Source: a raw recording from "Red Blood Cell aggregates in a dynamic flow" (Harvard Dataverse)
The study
Human red blood cells in their own plasma are sheared by a co-flowing second stream in a microchannel. Two samples, three hematocrits and five flow rates were filmed, one recording each, to detect aggregates and label them by size. Sample and temperature are confounded (#6 at 23 °C, #11 at 37 °C).

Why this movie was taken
It is one condition of that collection: sample #11, 5% hematocrit, 37 °C, 7.5 µL/hr, listed shear rate 17.3/s. Listed shear rates and image speeds do not always follow nominal flow rates across the set. This is an original greyscale recording without the detection overlay. Unlabelled cells, transmitted light, 20X. The two dark horizontal bands are the channel walls; entraining fluid is above, blood below. Flow is right to left (inferred from the images). Motionless specks are probably dirt. Cropped and downsized 2x, about 0.54 µm/pixel by the listed calibration. 60 frames, 0.125 s apart as listed, 0 to 7.4 s, subsampled from 160 frames/s, so events between frames are lost. Time since flow onset is unknown; no stimulus is recorded.

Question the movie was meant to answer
How are the red cells grouped in the blood layer under this flow condition, what sizes are any groups, and do they change while in view?

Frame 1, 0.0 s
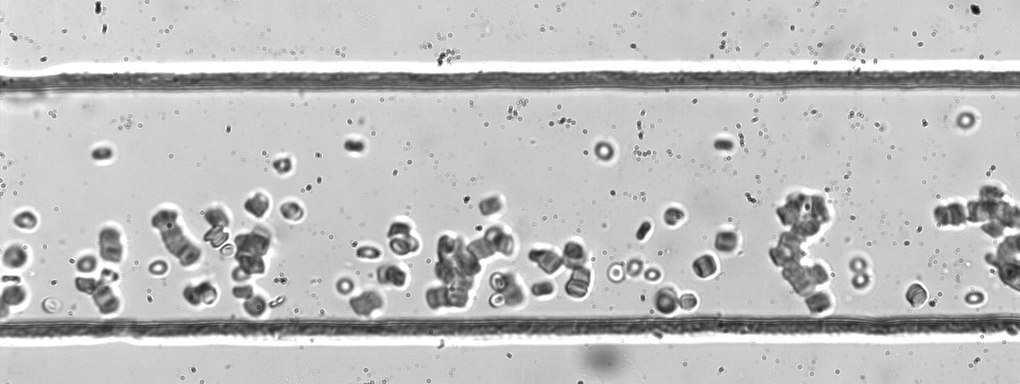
Human red cells in their own plasma are being drawn along a microchannel by a faster stream flowing beside them, which shears the blood layer. Red cells are flexible discs that, in other work, stack face to face into rouleaux when plasma proteins, chiefly fibrinogen, promote weak adhesion, by bridging or depletion. Shear brings cells into contact but also pulls stacks apart, so group size reflects a reversible balance between adhesion and flow. This recording probes that balance at 5% hematocrit, 37 °C and a listed 17.3/s.

At this moment adhesion is holding many cells together despite the flow. The blood layer along the lower wall contains single cells, pairs and short rouleaux, whose cross-banding marks discs stacked face to face, as in the close-up. Several stacks have also joined side to side and end to end into irregular clusters; the largest spans roughly 65 µm, nearly the depth of the cell layer. Plasma gaps separate the groups, as expected at low hematocrit. The few cells farther into the entraining stream are mostly alone, seen as face-on rings or tilted discs, probably because cells there are sparse and meet few partners. One frame cannot show whether these groups are growing, breaking or simply being carried through.

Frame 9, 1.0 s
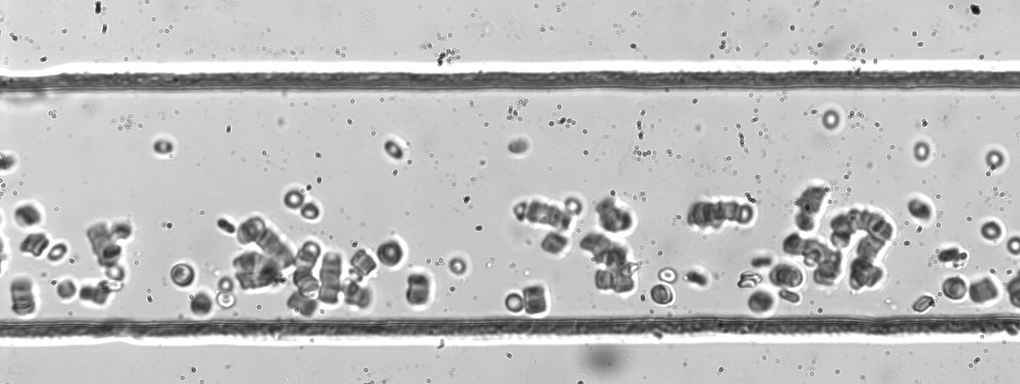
The flow is now pulling aggregates apart. Two large clusters have broken where they reach into faster mid-channel fluid. The one spanning the blood layer shed a short rouleau and an upper clump from its lower chain between 0.6 and 1.0 s, while the trailing cluster lost the rouleau on its leading side, which drew ahead as a free stack.

Cells at every height sped up steadily over this second, single cells high in the channel doubling from about 80 to 165 µm/s with no sign yet of levelling off. Growing pull, perhaps from uneven pumping, probably helped. Both clusters parted at junctions between stacks while the rouleaux stayed banded and intact, suggesting the small contacts joining stacks are weaker than broad face-to-face adhesion.

The trailing cluster also met an arched aggregate near 0.9 s, but a gap shows at 1.0 s, so lasting attachment is unproven. Cells near the upper wall lag mid-channel ones. Across the blood layer typical speeds change by only 1–2/s, but this mixes depths: a crisp stack near the lower wall moves about twice as fast as a blurred one higher up. The shear acting on each group therefore cannot be read from these speeds or set against the listed 17.3/s.

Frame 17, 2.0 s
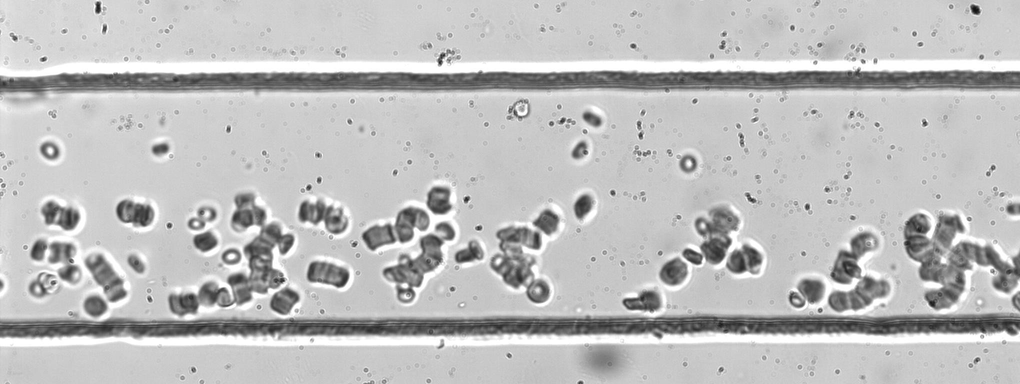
Shear is again undoing the weakest links in the aggregates while leaving the rouleaux intact. A branched cluster entering from upstream stretched from 1.4 to 1.6 s as its upper arm advanced nearly twice as fast as the hooked stack near the lower wall. It parted between 1.6 and 1.9 s, and the upper clump is now well ahead of the lower piece, whose stacks stay banded. Single cells higher in the channel gained about a fifth in speed by 1.4 s and then levelled off, so an unequal pull across a tall aggregate seems enough to split it without a fresh surge, although the flow is now over twice as fast as at the start.

Cells at the same height still differ about twofold in speed, and sharper cells tend to outrun blurred ones, probably because they travel at different depths, where flow also varies. The arched aggregate and its follower overlapped again, then appear apart by 1.6 s, so they probably did not bind firmly or simply crossed at different depths. Another large branched aggregate is entering, so upstream blood still supplies big groups; net growth or loss remains unresolved.

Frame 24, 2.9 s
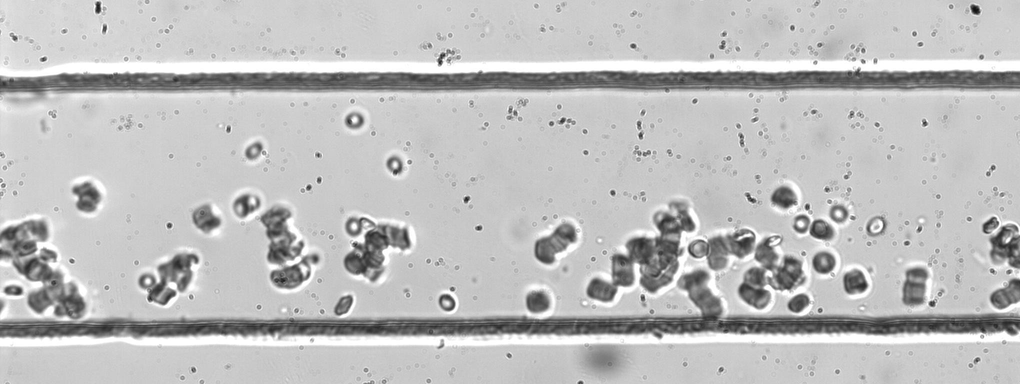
Shear is now bringing aggregates together as well as pulling them apart. Stacks in faster fluid catch slower pieces near the lower wall. By 2.3 s the upper rouleau of one cluster had pulled ahead of its lower stacks, then met the cluster in front at 2.5–2.6 s. That leading cluster had probably left its near-wall foot behind, and a following chain ran onto this foot from 2.6 s. They still touch at the downstream end, though the chain moves about twice as fast, so the contact may not last.

Upstream, two large branched aggregates converged by 2.8 s into a continuous-looking group, while one short rouleau almost stalled against the wall and trailed by 2.9 s. Friction or slow near-wall flow could explain that lag. The flow is gaining speed again: cells in and above the blood layer move about a fifth faster than at 2.0 s, so speed differences between heights are widening, which would drive both the collisions and the losses. Stacks remain banded throughout, so groups seem to exchange whole rouleaux through weak junctions. Overlap at different depths could mimic joining, so net growth remains unproven.

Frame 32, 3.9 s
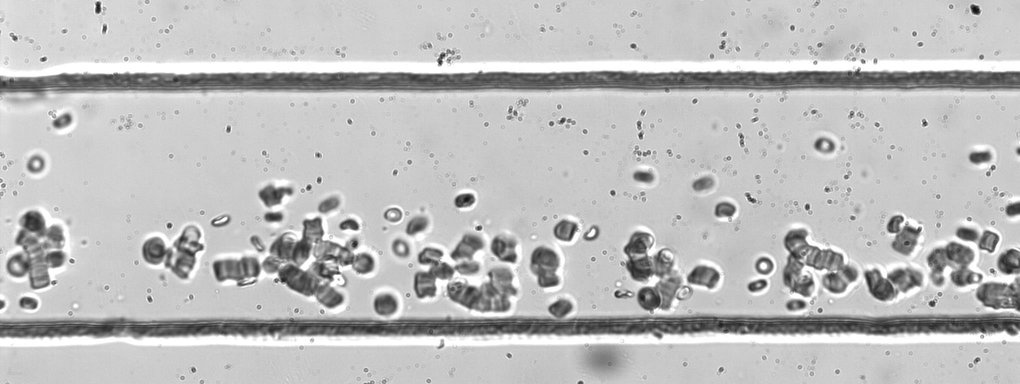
Shear briefly carries neighbouring aggregates into one long chain, then undoes it. Between 3.0 and 3.3 s two branched groups close up into a continuous-looking chain along the blood layer, roughly 140 µm long, about twice the largest group at the start. It still spans about that at 3.4 s, but by 3.5 s its near-wall, basket-shaped part has fallen behind and a plasma gap has opened where it met the faster leading part. The flow is now about three times as fast as at the start, but single cells above the layer no longer gain speed, so unequal pull along the chain, rather than a new surge, probably broke it.

The basket then trails at under half the speed of clumps above it, while a short banded rouleau edges ahead of the leading cluster by 3.9 s. By contrast, a compact group downstream, built around an upright rouleau, stays together while reorienting. Pale, crisp single cells also appear; one passes above the chain at about 690 µm/s, some 2.6 times as fast as a dark, blurred clump at similar height. Appearance here seems to report depth, with sharp cells in faster fluid, so overlapping layers could have exaggerated the chain. Large groups persist, without clear net growth.

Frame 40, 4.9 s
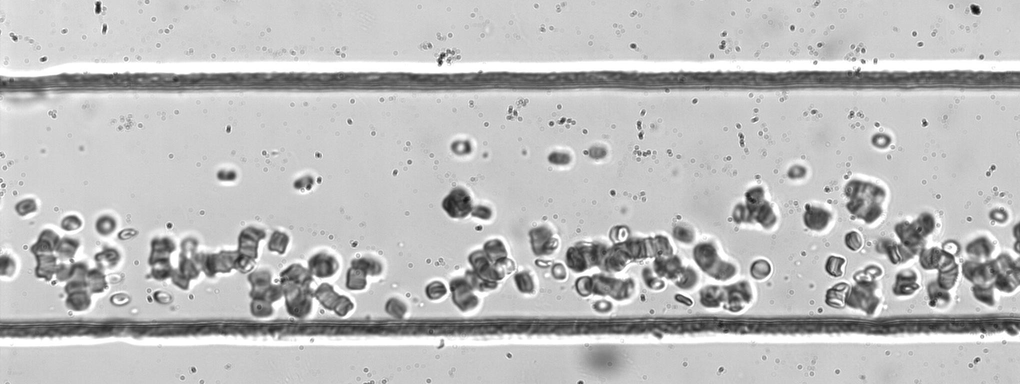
The supply of aggregates now reaches farther into the entraining stream, while stacks near the lower wall keep changing partners. From 4.1 s several compact clumps enter above the main layer, where most cells had been alone. One moves at about 1.6 times the speed of others at similar height, again suggesting different depths. It alternates between arched and compact views while staying together, probably by tumbling or bending in the shear.

Below it, a branched chain roughly 100 µm long at 4.4 s shows a plasma gap at 4.5 s, then looks continuous again from 4.6 s, about 120 µm long. Downstream, a following cluster catches slower near-wall stacks by 4.8 s. Overlap could mimic either joining.

Single cells high in the channel slow by about a quarter over this second, supporting an uneven drive. Weaker pull might help groups persist, but partners are still exchanged and net growth remains unproven.

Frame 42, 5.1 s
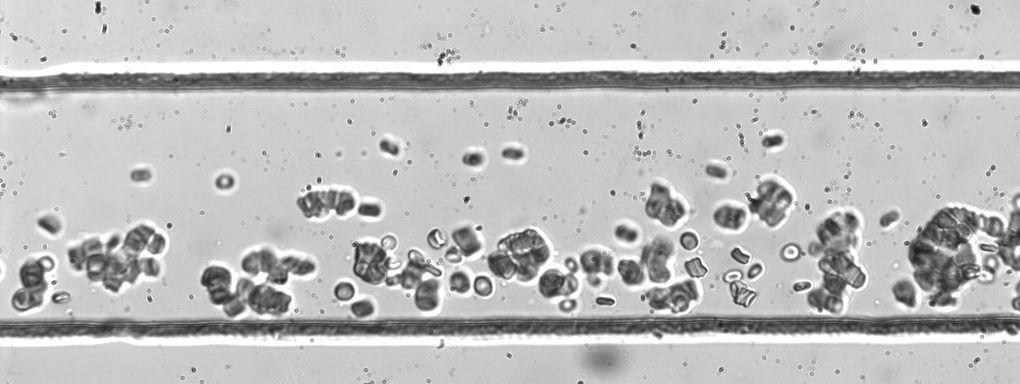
Shear is turning and folding whole stacks while leaving their face-to-face contacts intact. The fast clump above the main layer swings from a compact, probably near end-on view, through an arch, into a straight banded rouleau of at least five discs. This supports tumbling and bending over real growth, and shows that apparent size depends on orientation. A companion cell trails it closely.

The roughly 100 µm chain comes apart again. Its upper stacks gather into a compact group and move about twice as fast as the banded stack near the lower wall, and gaps open behind them.

Upstream, a branched cluster overtakes slower near-wall stacks to form a column about 50 µm tall. Behind it, a dense aggregate of similar height rolls forward as its top outruns its base, with a rouleau arching back toward the next group. Projection could exaggerate either contact. Single cells high in the channel are still slowing, by roughly a tenth since 4.9 s, so the chain is parting under a weakening drive; unequal pull again suffices, and net growth remains unproven.

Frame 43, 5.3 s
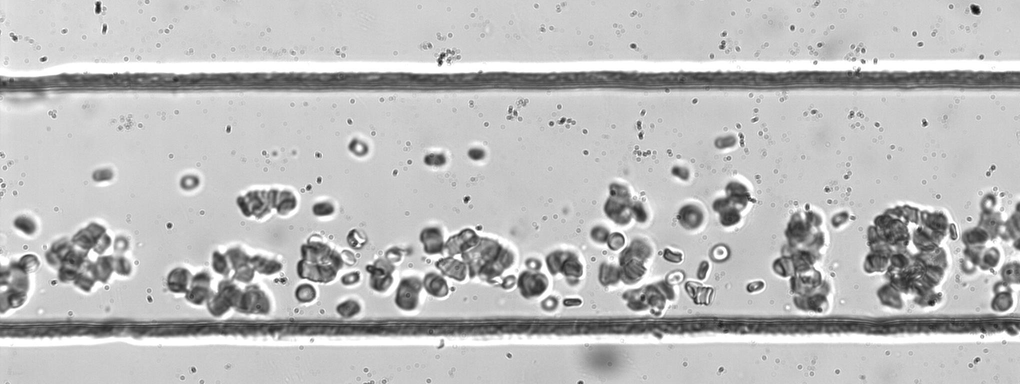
The large upstream aggregate is now rolling and folding rather than breaking. Its upper stacks advance while a separate near-wall cell or small stack below its leading side moves less than half as far, so the aggregate's body rides over this slow piece and appears to touch it. The rouleau that reached back toward the next group now curves down the aggregate's rear, and a plasma gap opens between front and rear stacks. The group, about 45 by 55 µm, thus seems loosely hinged, with rouleaux bending and pivoting at weak junctions. Projection could exaggerate the closure and the new contact.

The column ahead has so far held together, although its top gains about twice the distance of its base and swings it from leaning upstream to nearly upright. Higher up, the fast rouleau stays banded but pulls away from its companion cell, so that pair was probably not firmly bound. Unequal pull therefore does not always split tall groups at once; some of it is absorbed by rotation.

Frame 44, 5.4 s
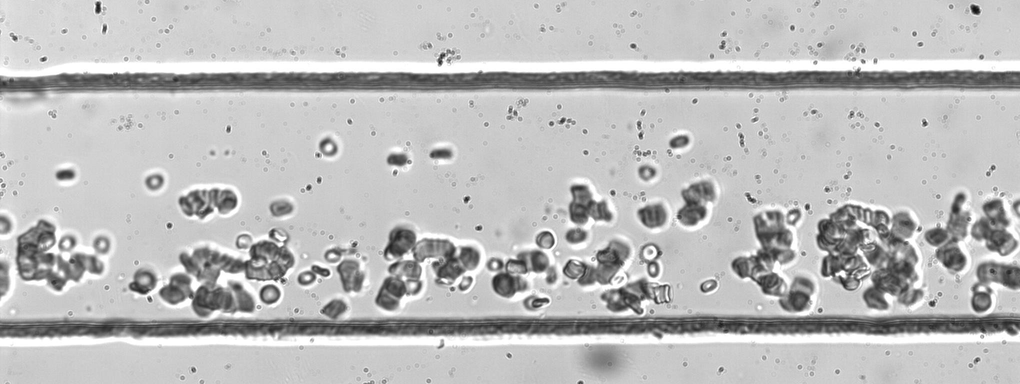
The two tall upstream aggregates are now being drawn out at their hinges, so rotation no longer absorbs all the unequal pull. The column's upper and middle stacks advance about 17 µm while its base gains only about 7 µm. The column has bent into a zigzag, and only a narrow contact, possibly just overlap, links the base to the rest.

In the dense aggregate behind, the front stacks move more than three times as far as the slow near-wall piece, which now lies beneath the rear stacks. It was therefore probably being overridden rather than firmly captured. The aggregate lengthens from about 45 to 57 µm as a plasma cleft opens through it, but a banded rouleau arching over the top still bridges the halves. This widening is loosening, not growth.

Downstream, a compact group catches the cluster ahead and appears to touch it, while the fast rouleau draws farther from its former companion.

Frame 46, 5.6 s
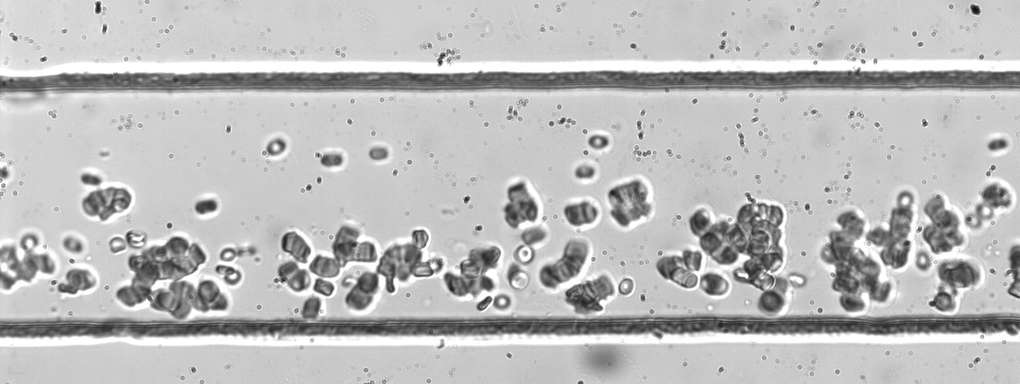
The dense aggregate has now failed at its hinge. By 5.5 s the cleft seen earlier runs right through it, and the front half then travels about twice as far as the rear, leaving a plasma gap of roughly 20 µm by 5.6 s. The bridging rouleau leaves with the front half, still banded, so it gave way at a junction rather than between stacked discs. The front half also looks sharper than the rear, so the halves probably lay at different depths, where unequal flow could help part them. Single cells above have slowed to about half their speed near 4 s, so this junction gave way without strong driving flow.

The column ahead has shed its base, and the front half rides over that slow base before catching the column's upper stacks by 5.6 s. Breakup thus feeds a new group, though overlap could mimic this contact. The column's lower stacks trail below, separated by plasma.

Farther downstream, a rouleau cluster opens into several short stacks. The fast rouleau folds compact again without losing its banding, while rear stacks of the dense aggregate remain grouped.

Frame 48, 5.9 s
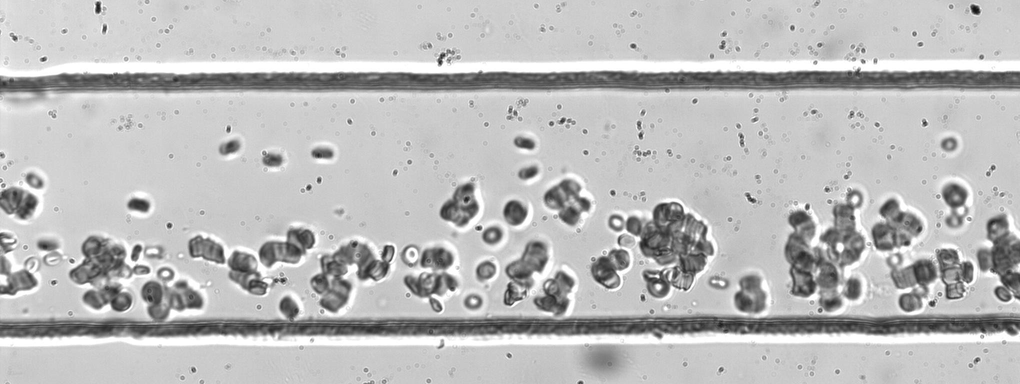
Flow is now packing the merged aggregate more tightly. Its rear stacks gain on its front, shortening the body from about 50 to 40 µm while it stays roughly 50 µm tall; a banded rouleau now wraps its rear. It holds together as it rolls, which makes real attachment between fragments of different origin more likely, though still unproven. At its leading edge, what looked like a short stack resolves into separate discs, so either face-to-face contact failed there or these cells only overlapped.

The abandoned near-wall base moves less than a third as far. A small pale body, perhaps a disc seen edge-on or a pair of platelets, crosses it at 5.8 s and emerges ahead at 5.9 s without slowing, so it passed at another depth and overlap here need not mean binding.

The dense aggregate's rear half, apparently joined to an upright rouleau, stretches around a plasma hole as its top outruns its foot. Downstream, another cluster's upper stacks pull clear of near-wall stacks. Joining and splitting thus continue together, without demonstrated net growth.

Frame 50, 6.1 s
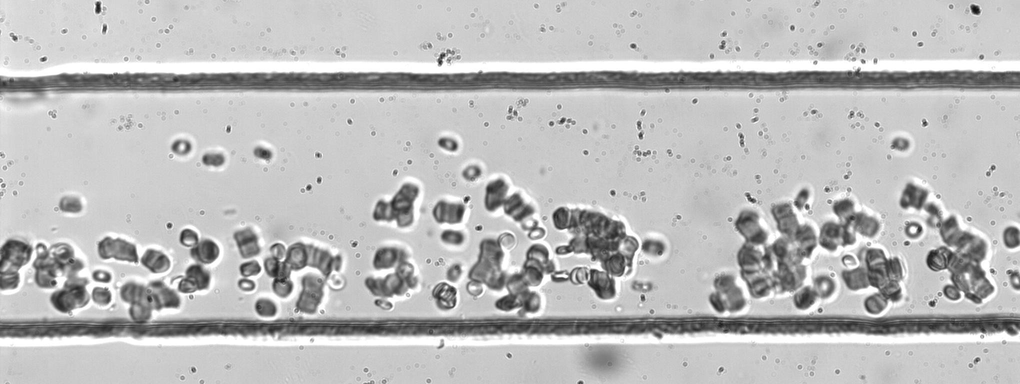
Shear is now unrolling the merged aggregate, so its earlier tightening looks like a phase of rolling rather than lasting compaction. Its upper rouleau swings forward faster than its lower and rear stacks, lengthening the body from about 40 to 46 µm and opening plasma notches at its leading side. The upper rouleau remains banded, and the main body stays joined. A blurred cell emerges behind at roughly 60% of the aggregate's speed; it was probably overlapping at another depth, though shedding is possible.

Just ahead, the four-lobed clump turns into a diagonal row of short banded stacks, again changing apparent size without clear growth. Below it, a compact group from upstream runs over slower near-wall stacks and appears to touch them, but overlap could mimic this contact.

Farther downstream, a short chain parts between stacks, leaving a roughly 10 µm plasma gap. Upstream, the group with the plasma hole closes up as it nears a slow near-wall stack. Rearrangement continues without demonstrated net growth.

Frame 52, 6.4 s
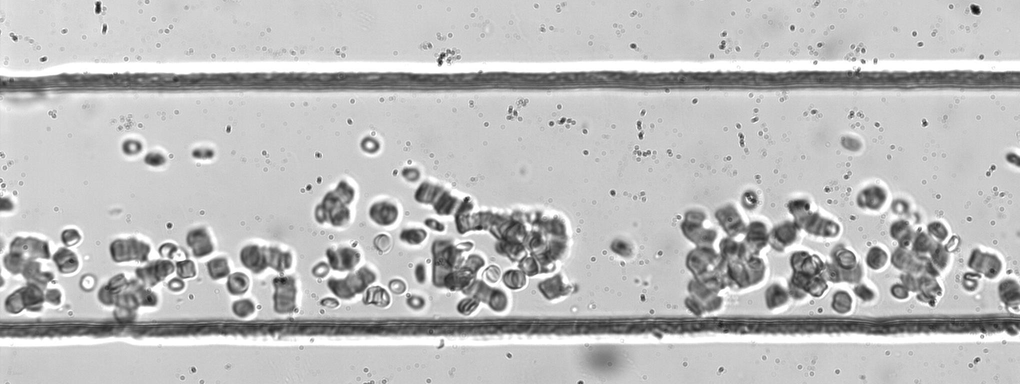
Shear is now extending the merged aggregate at its top while stripping stacks from its foot. The upper banded rouleau advances about 50 µm, against 35 µm for the aggregate's rear, so the body lengthens from about 46 to 61 µm. This looks like unfolding, not recruitment: the rouleau slides out as a straight arm, and another banded stack still curves around the rear. The arm catches the slower diagonal row ahead, giving an apparent group about 83 µm long, though the end-to-end contact is narrow and could be overlap. Meanwhile a short stack at the near-wall foot, moving only about 25 µm, separates across a plasma gap but keeps its discs together.

Upstream, another tall group overtakes a near-wall stack moving about half as fast and appears to touch it. Downstream, cells and stacks disperse from the front of a rouleau cluster. A nearby barrel-shaped stack turns nearly end-on, again changing apparent size without losing cells. Capture and shedding still run together, without demonstrated net growth.

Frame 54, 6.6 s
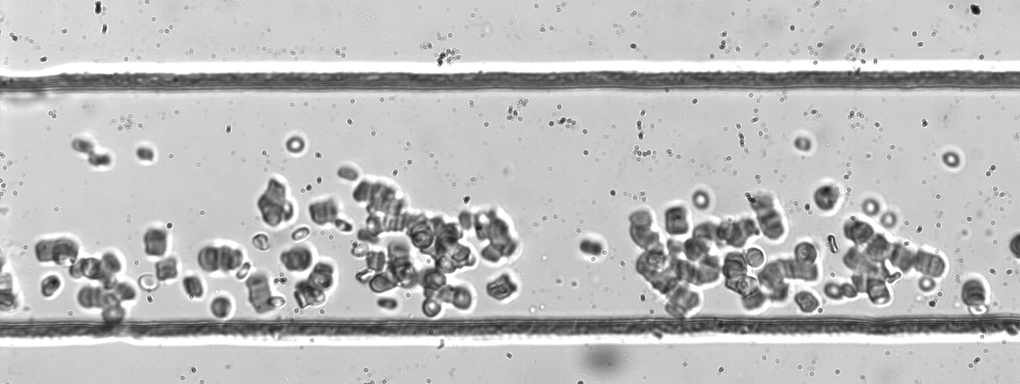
Shear is sliding stacks past one another, so the end-to-end chain described at 6.4 s was not firmly bound. The banded arm advances about 50 µm while the diagonal row ahead gains only about 32 µm, and the arm slips beneath the row. The merged aggregate's curved rear advances only about 28 µm, and a narrow plasma gap opens in front of it. The main body also rides over the slower near-wall group, making a roughly 88 by 70 µm apparent mass, probably partly overlap.

Just ahead, a compact object that looked like one round cell turns to reveal a short banded stack, so rouleaux seen end-on can be miscounted as single cells.

Upstream, a faster cluster closes a roughly 13 µm gap behind a tall group, forming an apparent mass almost 100 µm long, and a barrel-shaped stack catches the group behind it. Near the wall, one downstream cell creeps at about 30 µm/s, roughly a quarter of the mid-layer speed, as stacks pass above it. Large masses are still assembling, but net growth and lasting adhesion remain unproven.

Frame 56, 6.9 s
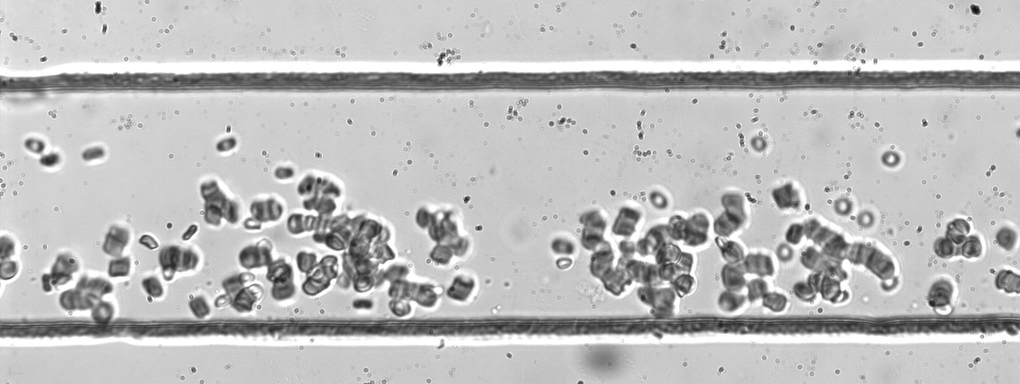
Shear is now undoing both of the large masses that had just formed, so their size came from brief encounters and overlap more than from firm binding. The merged aggregate has separated from its curved rear: the arm and body advance about 40–45 µm, the rear about 30 µm, and the plasma gap widens to roughly 14 µm. The body also leaves behind the near-wall stacks it was riding over, which move only about 16 µm. The arm now projects ahead of the slower row above it, still banded.

The nearly 100 µm upstream mass parts too. Its tall front group draws away from the slower middle group and from an upright stack at its top, while one stack that had overlapped the middle group leaves with the front. The group behind meanwhile closes in, and its long rouleau bends without breaking.

Single cells higher up keep nearly steady speed, and one turns from face-on to tilted, showing shear rotates lone cells as well. Net growth remains unproven.

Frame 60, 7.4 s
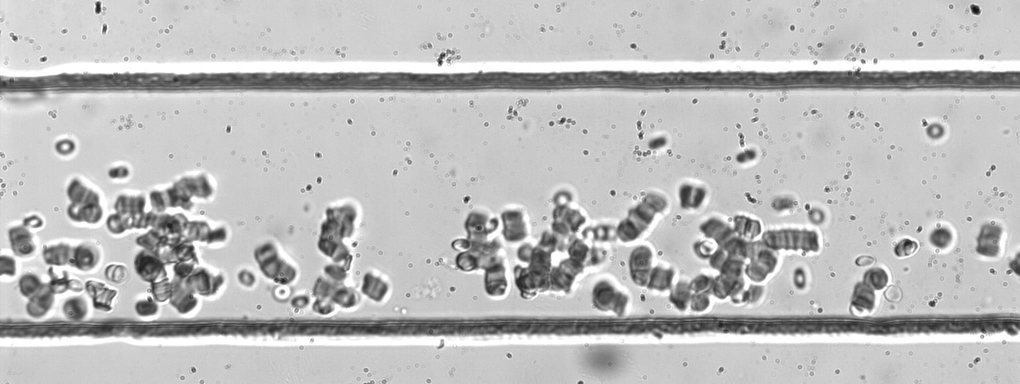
Flow is still trading whole stacks between aggregates up to the end of the recording. The merged aggregate's arm and body advance about 95 µm, whereas the lost curved rear advances about 55 µm, so their gap widens to roughly 50 µm. A blurred rouleau emerges between them; it was either shed or overlapping at another depth. The body runs over lower stacks, making an apparent mass about 60 by 70 µm, while the slower row above unfolds into a banded line.

Upstream, a clover-like clump opens into a straight rouleau of about five discs and catches the group ahead, apparently touching it end-on. The tall front group leaves its near-wall foot behind as a separate stack. Two lone cells higher up turn from face-on to tilted, and lone cells have sped up by about a fifth since 6.9 s, so the drive is rising again.

Across these 7.4 s, the flow rose about threefold and then fell to roughly half its peak, yet large groups, short rouleaux and single cells coexisted throughout. Rouleaux mostly keep their face-to-face contacts while junctions between them give way, as in a reversible hierarchy of adhesion. Net growth and firm capture remain unproven.

